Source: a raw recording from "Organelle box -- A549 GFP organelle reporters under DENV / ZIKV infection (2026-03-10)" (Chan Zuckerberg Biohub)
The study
Live A549 human lung adenocarcinoma cells, each well carrying one GFP-tagged organelle marker, were imaged in 3D every 6 h on a spinning-disk confocal in two uninfected control wells, a Dengue-virus well and a Zika-virus well.

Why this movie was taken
It is one of 16 fields from the Zika well D5 with the G3BP1 marker, part of a collection made to compare organelle reporters with and without virus. It was not chosen for what it shows and may be uneventful. Left panel: GFP-tagged G3BP1 (a marker for stress granules), maximum projection that may not span the full cell depth, gamma 0.7; the brightest parts can saturate. Right panel: label-free phase of the same field, one plane, reconstructed from brightfield. 0.353 µm per pixel. Only 4 frames, at 0, 6, 12 and 18 h after the first; filming began a few hours after virus was added, at an unstated dose. No channel reports which cells are infected. Cells can move, divide or detach unseen between frames. No bleaching, drift or focus correction was added. Contrast is fixed across the related movies; fields of one well may overlap and are not independent replicates.

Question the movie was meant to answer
Does the distribution or brightness of G3BP1-GFP, or the shape and number of the cells, change over 18 h in a Zika-infected well, and how does this compare with control and Dengue wells?

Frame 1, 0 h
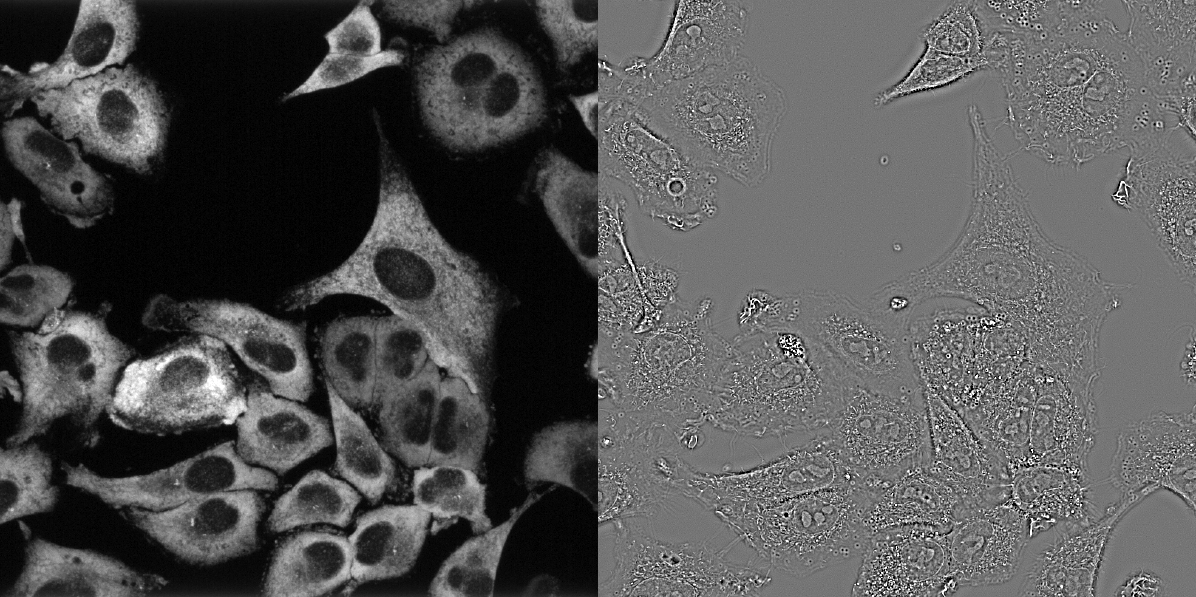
G3BP1 is an RNA-binding protein that these A549 cells normally keep dispersed in the cytoplasm. When stress blocks translation initiation, often through eIF2α phosphorylation, ribosomes run off and expose mRNA, and G3BP1 crosslinks it into stress granules within minutes to an hour. Zika virus makes double-stranded RNA at ER membranes, which can activate the kinase PKR. In other studies, however, Zika limits granule assembly and uses G3BP1 to support replication, so an infected cell need not form granules. This experiment asks which way the balance tips.

For now the cells look largely unstressed by this measure. G3BP1-GFP fills the cytoplasm almost evenly and is largely excluded from the nuclei, and the few tiny specks or short bars beside some nuclei are too sparse to resemble a full granule response. One cell is far brighter and patchy, probably from higher reporter expression or a thicker body; saturation there could hide granules. Most cells are spread and attached, with nucleoli visible in phase, some in a tight cluster and others bordering open substrate. One large cell has two nuclei, so a division probably failed or two cells fused earlier. Nothing here identifies infected cells, and viral protein may still be scarce this early.

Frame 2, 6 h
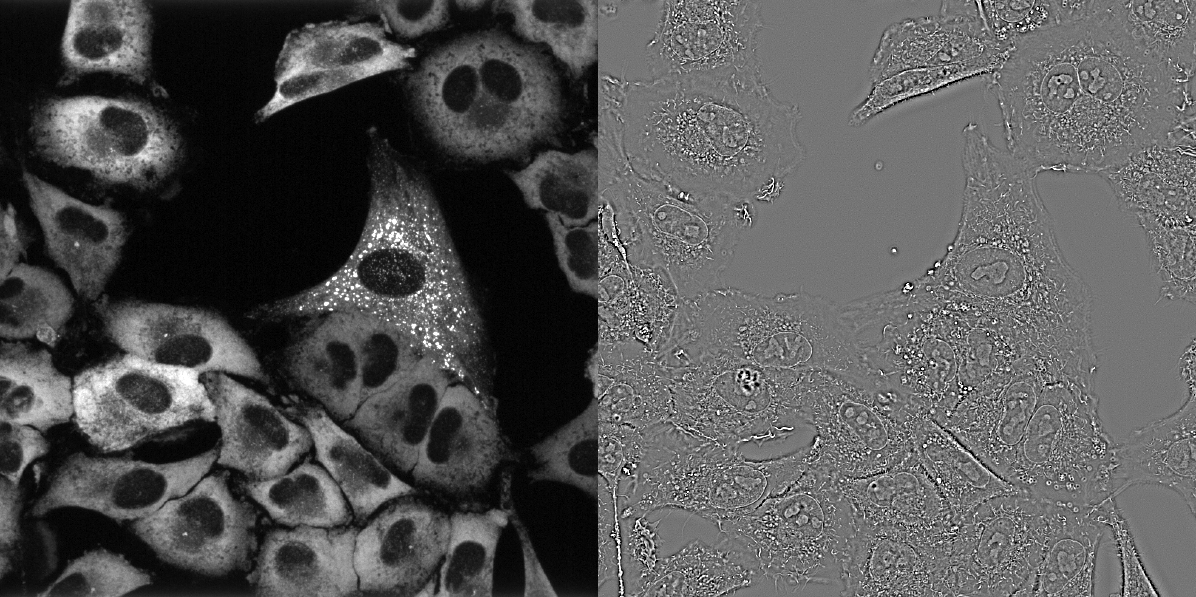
One cell has switched into a full stress-granule response. The large, spread cell above the cluster held smooth G3BP1 at 0 h, and now carries well over a hundred bright granules, densest around its nucleus and finer toward its tip. The cytoplasm between them has dimmed by about a third while the cell's total signal has hardly changed, so existing G3BP1 has probably condensed there rather than simply being made in excess. This suggests that translation initiation stalled and released mRNA for G3BP1 to crosslink. Viral double-stranded RNA activating PKR is a plausible trigger, but oxidative or other stress would look the same, and infection is unmarked. The 6 h gap hides when the granules formed and whether they come and go.

The cell stays spread and attached, so it is not visibly dying. Its touching neighbours keep diffuse G3BP1, with only occasional specks, which argues for a cell-specific trigger over a well-wide stress. The brightest cell has flattened and shows no clear granules, while cells nearby have shifted and spread into closer contact, so motility continues.

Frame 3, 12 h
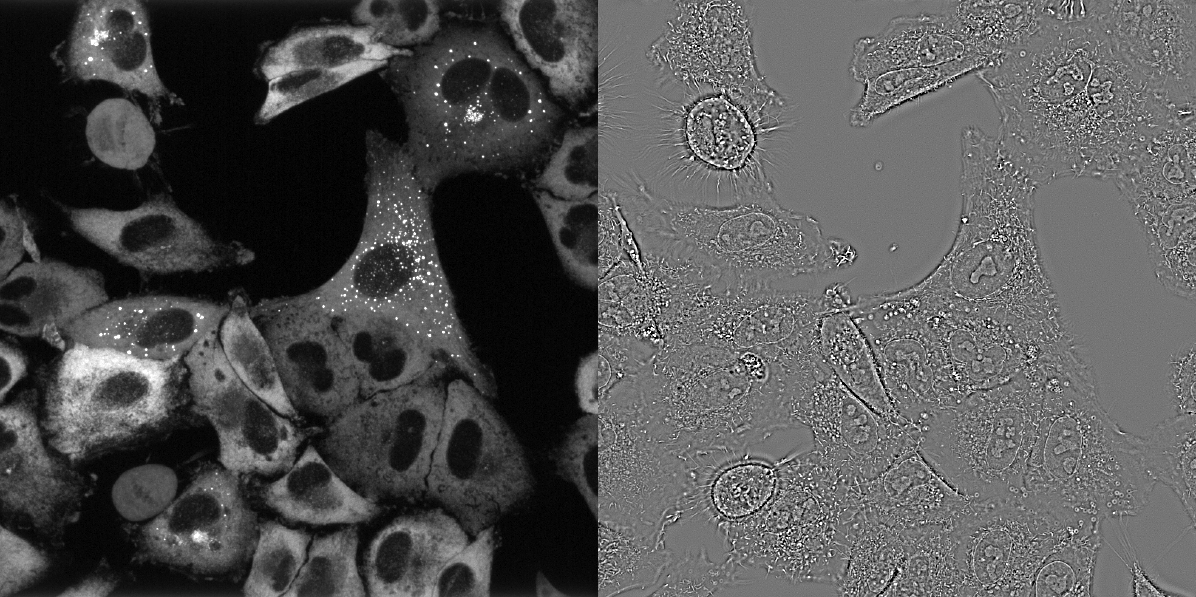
The stress-granule response has spread from one cell to at least five. G3BP1 has condensed in the binucleate cell, a cell above the brightest one, a cell at the upper left edge and one low in the cluster. All four looked essentially diffuse at 6 h. They are scattered among granule-free neighbours, which supports stress being triggered cell by cell, as asynchronous Zika replication and PKR activation could do, though infection remains unmarked. In infected A549 cells elsewhere, PKR-dependent eIF2α phosphorylation rose only after 12 h of infection (PMC10653888), so a staggered wave at about this stage would fit. In the binucleate cell, granules ring the nuclei and crowd beside them.

The first responder still has granules, but about a third fewer. Those left are no larger, and the cytoplasm between them has brightened again, so partial disassembly explains this better than fusion. Persistent stress and repeated assembly would look alike at this sampling. The brightest cell remains diffuse, so high reporter level alone is not sufficient.

Two cells have rounded up on retraction fibres, and G3BP1 fills them around a darker central band, probably aligned chromosomes after nuclear envelope breakdown. They look mitotic rather than dying, so part of the population is still cycling.

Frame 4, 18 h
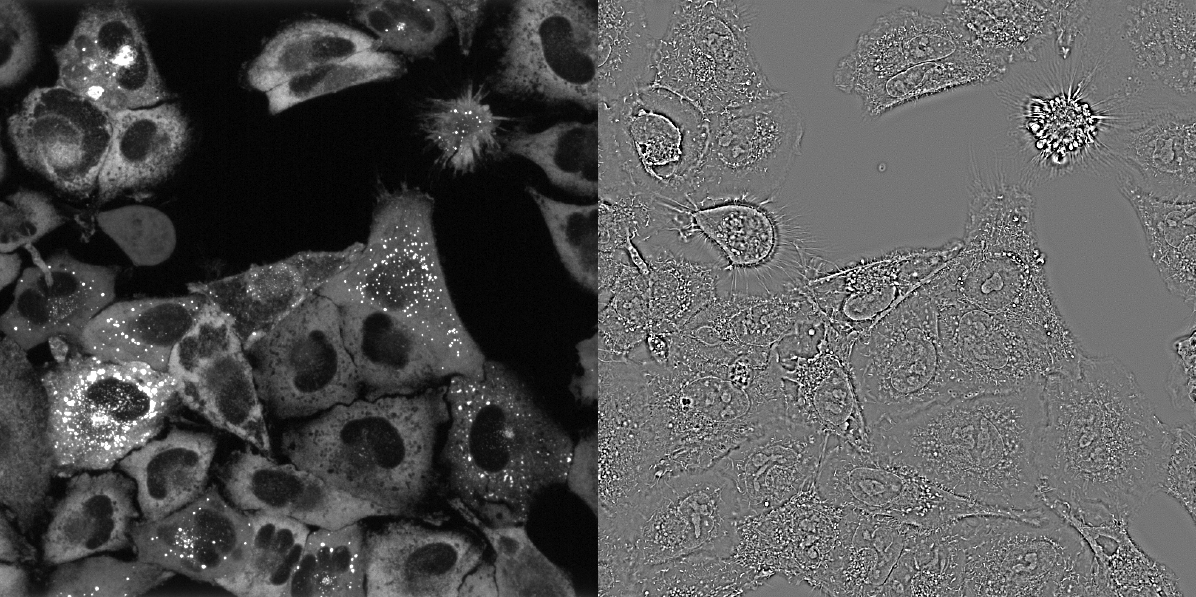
The stress response has now reached the brightest cell, whose diffuse G3BP1 has condensed into crowded granules of mixed size; those over its nucleus probably lie above or below it in the projection. It stayed diffuse for 12 h, so something new probably stalled translation. Binucleate cells at the left and top edges, one at the cluster's right edge and a lobed-nucleus cell below have also converted, while most earlier responders keep granules. The response is thus lasting or recurrent, and still cell by cell.

A second kind of damage appears: massive vacuolation. In an upper-left cell and another above the cluster, what is probably the cell's own nucleus and organelles is packed into a compact body, separated from the outer cytoplasm by a wide G3BP1-poor space; a neighbouring cell holds irregular vacuoles. Zika elsewhere swells the ER into large vacuoles before a paraptosis-like death (PMC6971992), a possible but untested cause. Two of the three lack granules, and one has only fine specks, so vacuolation and granules are largely separate responses.

The upper binucleate responder is gone from its place, where a shrunken, heavily blebbed cell with a few granules remains, probably the same cell dying. Paired cells near both former mitotic cells suggest division continued, and another cell has rounded on retraction fibres with G3BP1 throughout, probably entering mitosis. Indented nuclei are common among granule-free cells, but they were present at 0 h and occur in uninfected wells, so they do not mark infection.

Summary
G3BP1 normally stays dispersed in the cytoplasm. When translation initiation stalls and ribosomes run off, exposed mRNA lets it condense into stress granules. At 0 h nearly all cells kept it diffuse. By 6 h one large, spread cell had filled with granules, by 12 h at least five cells had them, and by 18 h roughly twice as many, including the brightest cell. Converted cells sat among diffuse neighbours, some touching them, so the trigger probably acts within individual cells. Zika double-stranded RNA activating PKR at different times would fit: in infected A549 cells elsewhere, PKR-dependent eIF2α phosphorylation rose after 12 h of infection and peaked at 24 h, though Zika did not arrest translation there (PMC10653888). Several responders still had granules 6–12 h after they first appeared, so the stress lasts or recurs.

Meanwhile cells migrated and closed gaps. Two cells had rounded at 12 h, probably in mitosis, with paired cells near them at 18 h, when a third had rounded. By 18 h about three cells held huge vacuoles, and a binucleate responder was replaced by a blebbed, granule-bearing remnant, the only probable death visible among the responders.

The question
Largely answered for distribution. Granules per cell-covered area rose about ninefold over 18 h here (compare 0 h with 6, 12 and 18 h). A second field of this Zika well also rose about ninefold and one Dengue field about fivefold, both mostly from 12 h. Three fields from the two uninfected wells stayed at or below their low starting density, with no cell showing a full granule response. The response therefore goes with the virus wells, but these are single wells and few fields, and no marker shows which cells are infected.

Brightness mainly redistributes: in the first responder the cytoplasm dimmed by about a third by 6 h with little change in total signal. Mean signal over cells fell by about a fifth here and a tenth in the three controls, partly because cells spread; saturation and projection limit that reading. Shape changes include spreading, mitotic rounding, vacuolation and one collapse at 18 h. Cell-covered area grew from about 53 to 65%, so there is no mass loss, but movement across the borders prevents a reliable count.

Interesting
1. Granules thin out without clearly growing. The first responder loses more than half of its granules between 6 and 18 h, while their typical size stays about the same and its cytoplasm brightens, so partial disassembly fits better than fusion. Large juxtanuclear clumps, as in the upper-left responder, were already present at 12 h. Moderate confidence; minute-scale imaging and a nascent-protein assay would show whether translation recovers.

2. Massive vacuolation arises in this well. At 18 h an upper-left cell and one above the cluster have what is probably their own nucleus and organelles drawn into a compact body inside a wide G3BP1-poor space; a second field of the well has similar cells with nucleoli visible in the body, and none was seen in the uninfected fields examined. Zika-induced swelling of the ER before paraptosis-like death (PMC6971992) is a plausible cause; an engulfed cell is less likely. ER, membrane and DNA dyes with double-stranded RNA staining would test this.

3. Indented and lobed nuclei are not a sign of infection here. They are present at 0 h in the cluster and common in uninfected wells, so this line's nuclear irregularity or failed divisions may suffice. Granule-free cells could still be infected, since Zika blocks arsenite-induced granules in other cells (PMC5531678); viral-protein staining plus an arsenite challenge would test that.

